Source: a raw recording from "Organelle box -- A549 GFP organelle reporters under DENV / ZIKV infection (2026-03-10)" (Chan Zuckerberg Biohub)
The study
Live A549 human lung adenocarcinoma cells, each well carrying one GFP-tagged organelle marker (NPM1, H2BC21, ACTB, SLC3A2 or G3BP1), were imaged in 3D every 6 h on a spinning-disk confocal in two uninfected wells, one Dengue-infected well and one Zika-infected well.

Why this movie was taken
It is one of 16 fields from Zika well D4 with the SLC3A2 marker, part of a collection for comparing organelles across conditions; it was not chosen for what it shows. Left: GFP-SLC3A2, a plasma-membrane marker, as a maximum projection that may not span the cells' whole depth, reduced in size, gamma 0.7, brightest parts may saturate. Right: label-free phase of the same field, one plane, reconstructed from brightfield. Four frames, at 0, 6, 12 and 18 h after the first; filming began a few hours after virus was added (exact time and dose not given). 0.353 µm per pixel. No channel reports which cells are infected. Cells can move, divide or detach unseen between frames. Contrast is fixed across movies; bleaching, drift and focus are uncorrected. Fields of one well may overlap and are not independent replicates.

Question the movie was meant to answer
Do the distribution or brightness of the plasma-membrane marker, and the shape, number or attachment of the cells, change over 18 h in a Zika-infected well, and does any change differ from uninfected wells?

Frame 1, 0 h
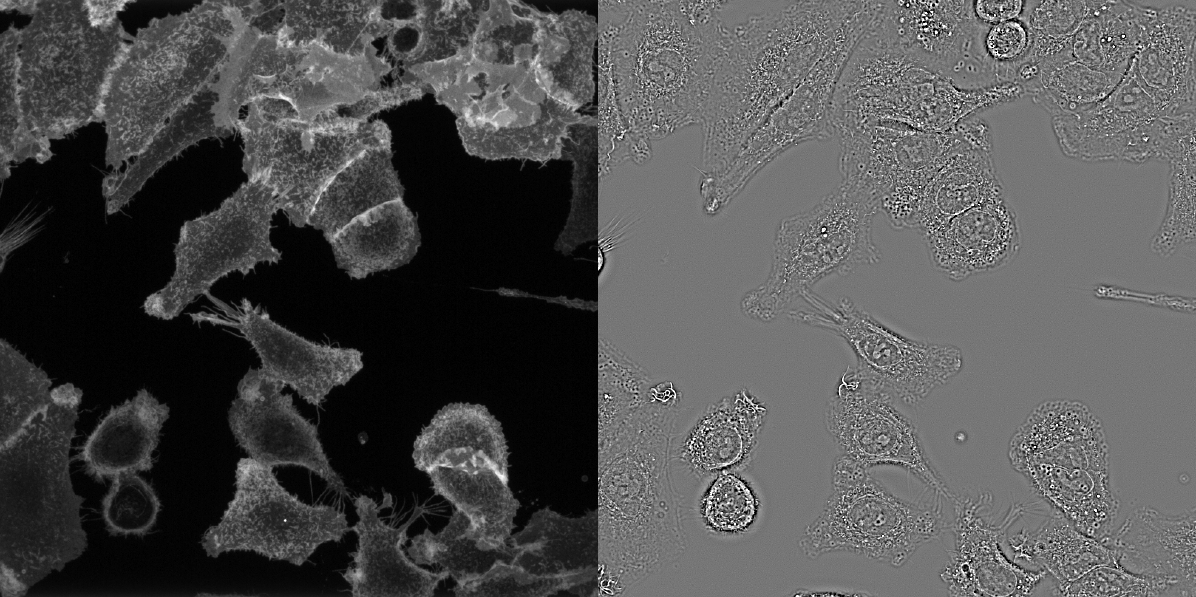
These A549 cells display SLC3A2 (CD98 heavy chain) across their plasma membranes. In other work, this glycoprotein carries amino-acid transporters such as LAT1 to the surface and binds β1 integrins, linking nutrient uptake to adhesion. Zika virus enters by endocytosis and replicates on ER membranes, so any effect on surface SLC3A2 would probably be indirect, through altered synthesis, trafficking or adhesion. The experiment asks whether the marker or cell attachment changes as infection proceeds.

A few hours after virus addition, most cells are spread and attached, some in a crowded patch and others scattered over open substrate. GFP-SLC3A2 outlines short, microvillus-like protrusions over their surfaces, and phase shows nuclei with distinct nucleoli. The marker is brightest where neighbours touch, probably because two upright membranes add together in projection; smoother bright sheets in the crowded patch probably are overlapping lamellae. Bundles of thin processes at some cell ends look like retraction fibres, suggesting migration. A rounded cell with a ring of marker, beside a partly rounded neighbour, could be mitotic, newly divided or loosening. Two touching round cells in the crowded patch could be the same. Their centres are dark and the lower one has its own SLC3A2 ring, so they carry the marker and their tops probably rise above the projected depth. Nothing here identifies infected cells, and rounding alone is not evidence of infection.

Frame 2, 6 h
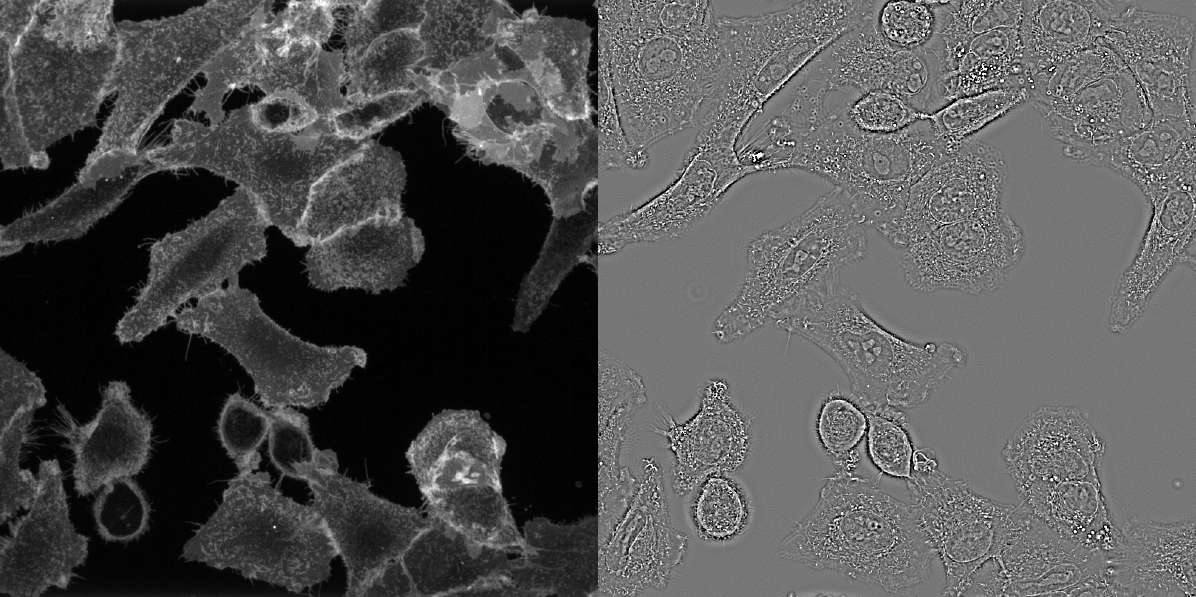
The cells are still migrating, respreading and probably dividing, with no widespread detachment. The isolated cell that ended in thin fibres now has a broad, microvillus-covered end meeting its upper neighbour. It has respread toward those fibres, which weakens my reading of them as the mark of a departing rear; they may have kept adhesions that guided re-extension. An elongated cell now reaches out from the crowded patch into open substrate.

Just below the respread cell, two similar compact cells occupy the place of one spread cell, and another pair in the patch is joined by a narrow bridge. Both pairs are probably recent daughters, although no mitosis was caught. The ring-marked cell is still rounded, if it is the same one. Mitosis usually takes about an hour, so weak attachment or slow spreading now seems likelier.

SLC3A2 still lines protrusions and contacts, with no obvious internal build-up, so nothing here points to a Zika effect.

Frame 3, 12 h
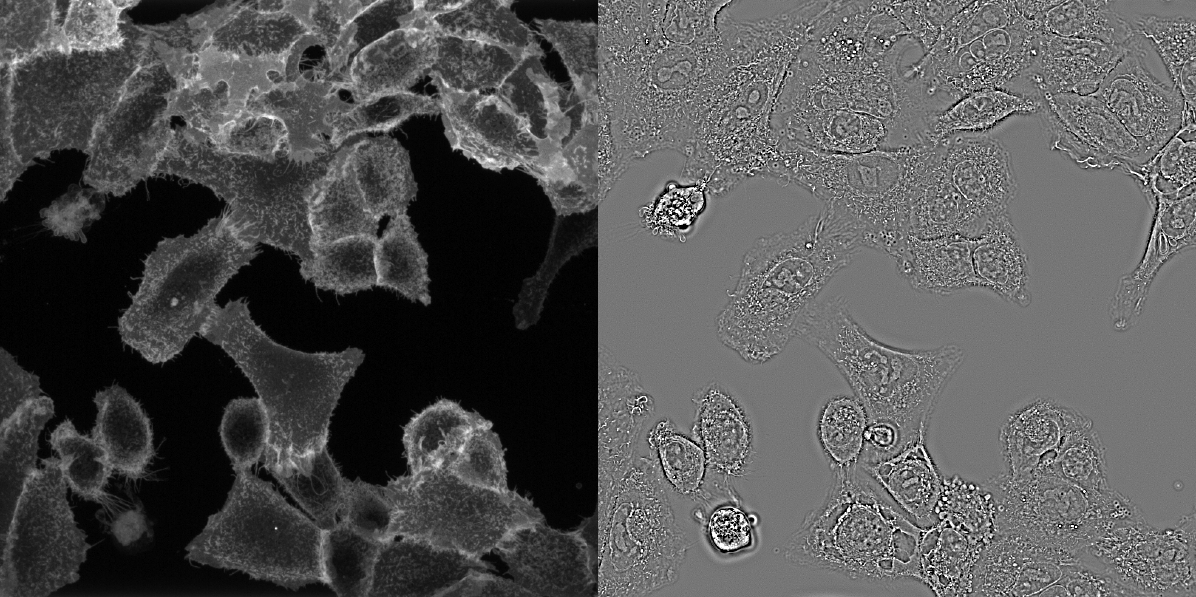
Cells are still dividing and spreading, while two probable deaths or detachments and a first clear perinuclear cavity appear. The two stacked cells at the patch's free edge are now four smaller cells. Both probably divided, perhaps nearly in step because they were sisters. The bridged pair in the patch has lost its bridge, consistent with finished abscission, and the left cell has flattened somewhat.

In a spread cell below the respread one, phase shows a clear crescent along part of the nuclear region and small angular chambers near its border. SLC3A2 continues over the crescent without a rim, so it is probably an internal space; the border chambers could be gaps between neighbours. ER-derived vacuoles are known from Zika infection (PMC6971992), but this cell's infection state is unknown.

A shrunken, refractile body has appeared where the elongated cell at the patch's left edge had been, and another, blebbed, lies near where the ring-marked cell was. Their marker is hazy, probably because they have lifted from the focal range. Death is likeliest, but identity is uncertain: the ring-marked cell could instead be one of the two compact cells just above. In other work, wild-type A549 cultures kept their coverage for six days after low-dose Zika infection (PMC7349056), so two cases could be background loss.

SLC3A2 remains on protrusions and contacts; one cell's bright internal spot could be a large endosome or debris.

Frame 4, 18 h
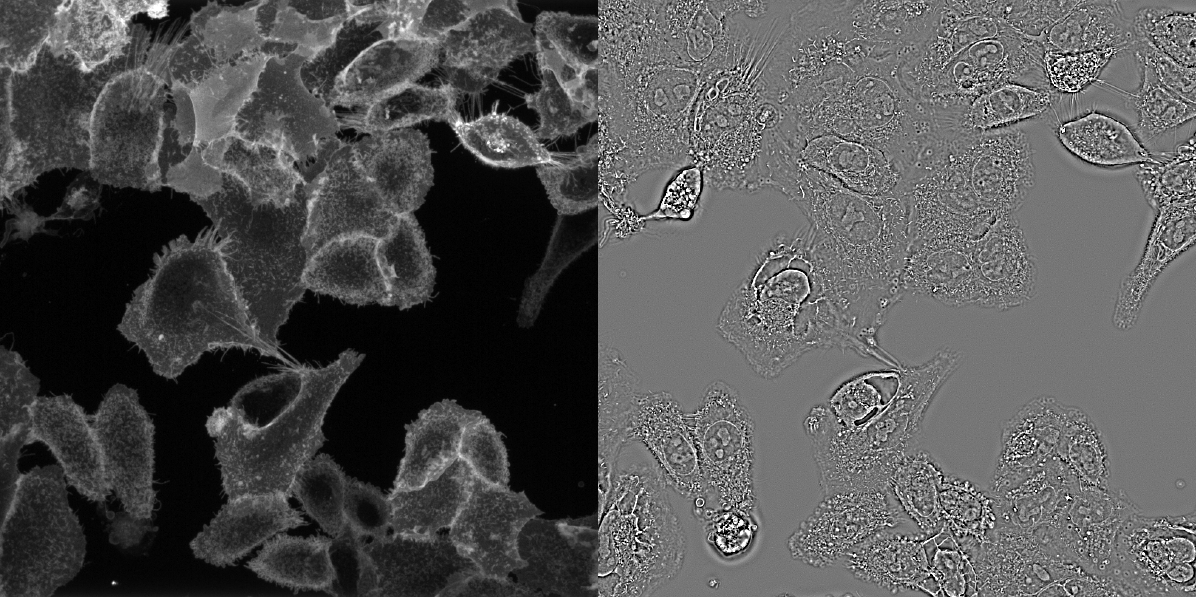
Several cells are pulling back from neighbours, and clear spaces around nuclei have become more widespread. The respread cell and its upper neighbour, broadly joined at 12 h, are linked only by fine SLC3A2-lined tethers, probably membrane drawn out where adhesions held. In the upper neighbour, phase shows a clear crescent capping the nucleus and a coarse granular mass on its other side. The crescent has no SLC3A2 rim, so it is probably internal. Zika can cause ER-derived vacuoles (PMC6971992) and gathers its replication sites on one side of the nucleus in A549 cells (PMC13288479); both would fit, but nothing here marks virus or ER.

The respread cell now borders a chamber with a smooth SLC3A2 rim. Inside is a body that seems to have its own nucleus, while the respread cell's nucleus lies outside. This is probably the compact cell that sat there at 12 h, now overlapped, engulfed or itself hollowed by a clear space. Other cells near the lower field edge also show angular chambers or sharp perinuclear contours. Three uninfected fields show nothing comparable at this time.

The spread cell that had the crescent has probably divided into two, and the earlier daughter pairs have flattened, so growth continues. At the patch's right, one cell has become narrow and refractile with a central cluster of bright SLC3A2 spots, perhaps endosomes or folded surface; beside it lies a shrunken granular cell trailing fibres. The patch-edge body now has long processes, weakening my death reading, if it is the same cell; the lower blebbed body remains rounded. Elsewhere SLC3A2 still lines surfaces without general loss.

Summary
SLC3A2 carries amino-acid transporters to the surface and binds β1 integrins, so its tag reports the membrane these A549 cells use for feeding and adhesion. It stayed on microvillus-like protrusions and cell contacts from 0 to 18 h, while the cells beneath kept rearranging. Between 0 and 6 h, a fibre-ended cell respread toward its earlier fibres, and probable daughter pairs appeared. By 12 h, two stacked cells at the patch edge had become four, and another pair had lost its bridge, consistent with completed abscission. Two refractile bodies also appeared, probably dying or detaching cells, and one spread cell showed a clear crescent along its nuclear region. By 18 h, that cell had probably divided, while the respread cell and its upper neighbour had separated except for thin tethers. Perinuclear spaces were then more widespread: the upper neighbour had a clear crescent, and the respread cell bordered a rimmed chamber probably holding the former compact cell. One narrow, refractile cell carried bright internal SLC3A2 spots. One refractile body had long processes, so it may be a living, retracted cell; the other stayed rounded. Overall, growth and migration continued alongside limited rounding or loss and spreading internal cavities.

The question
This movie answers the question partly. SLC3A2 stayed mainly at the surface, and its mean brightness in marked cell area varied by only about 6% across the four frames, ending about 3% below the start. Three uninfected fields ranged from 3% lower to 19% higher and two other Zika fields from 11% lower to 3% higher, so brightness gives no clear effect. There was no widespread detachment: covered area grew here and in all the comparison fields, and divisions appear to outnumber losses, though cells also cross the field edge. Ringed, rounded cells also persist in an uninfected field, so rounding alone is not specific. The clearest difference is inside the cells. Strong phase contrast rose from about 13% to 28% of cell area here, and from 15% to 21% and 9% to 18% in two other Zika fields, but fell from 14–15% to 11% in the three uninfected fields. Some of this is rounding and cell edges, but cavities contribute, and the uninfected fields show none comparable at 18 h. This fits a late effect of infection but does not establish it: all the Zika fields come from one well, the uninfected fields come from two, and no channel marks infected cells.

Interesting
1. Clear perinuclear spaces appear at 12 h and spread by 18 h. In the tethered upper cell the crescent has no SLC3A2 rim and a granular mass lies on the nucleus's other side, so an internal, perhaps ER-derived, vacuole beside clustered replication sites is plausible. The spaces are clear; my confidence in a viral origin is moderate. ER and viral-antigen staining with full z-stacks would test it.

2. The smooth-rimmed chamber bordering the respread cell is different: it probably holds a whole compact cell with its own nucleus. In other work, entosis leaves an inner cell surrounded by a vacuole inside its host (PMC7563411), but simple overlap or a cavity within the compact cell would look similar. Full z-stacks, frequent imaging and LAMP1 would separate these.

3. The stacked cells both probably divided between 6 and 12 h. They may be sisters with similar cycle lengths, or this may be chance; my confidence in division is high, in shared ancestry low. Lineage tracking with a FUCCI reporter would test it.

4. Smooth, bright, sharp-edged sheets persist in the crowded patch beside microvillus-rich surfaces. They are probably overlapping lamellae, but could be membrane domains lacking microvilli; confidence is moderate. Optical sections with mosaic labelling would show whether one or two cells contribute, and ezrin staining would test for missing microvilli.

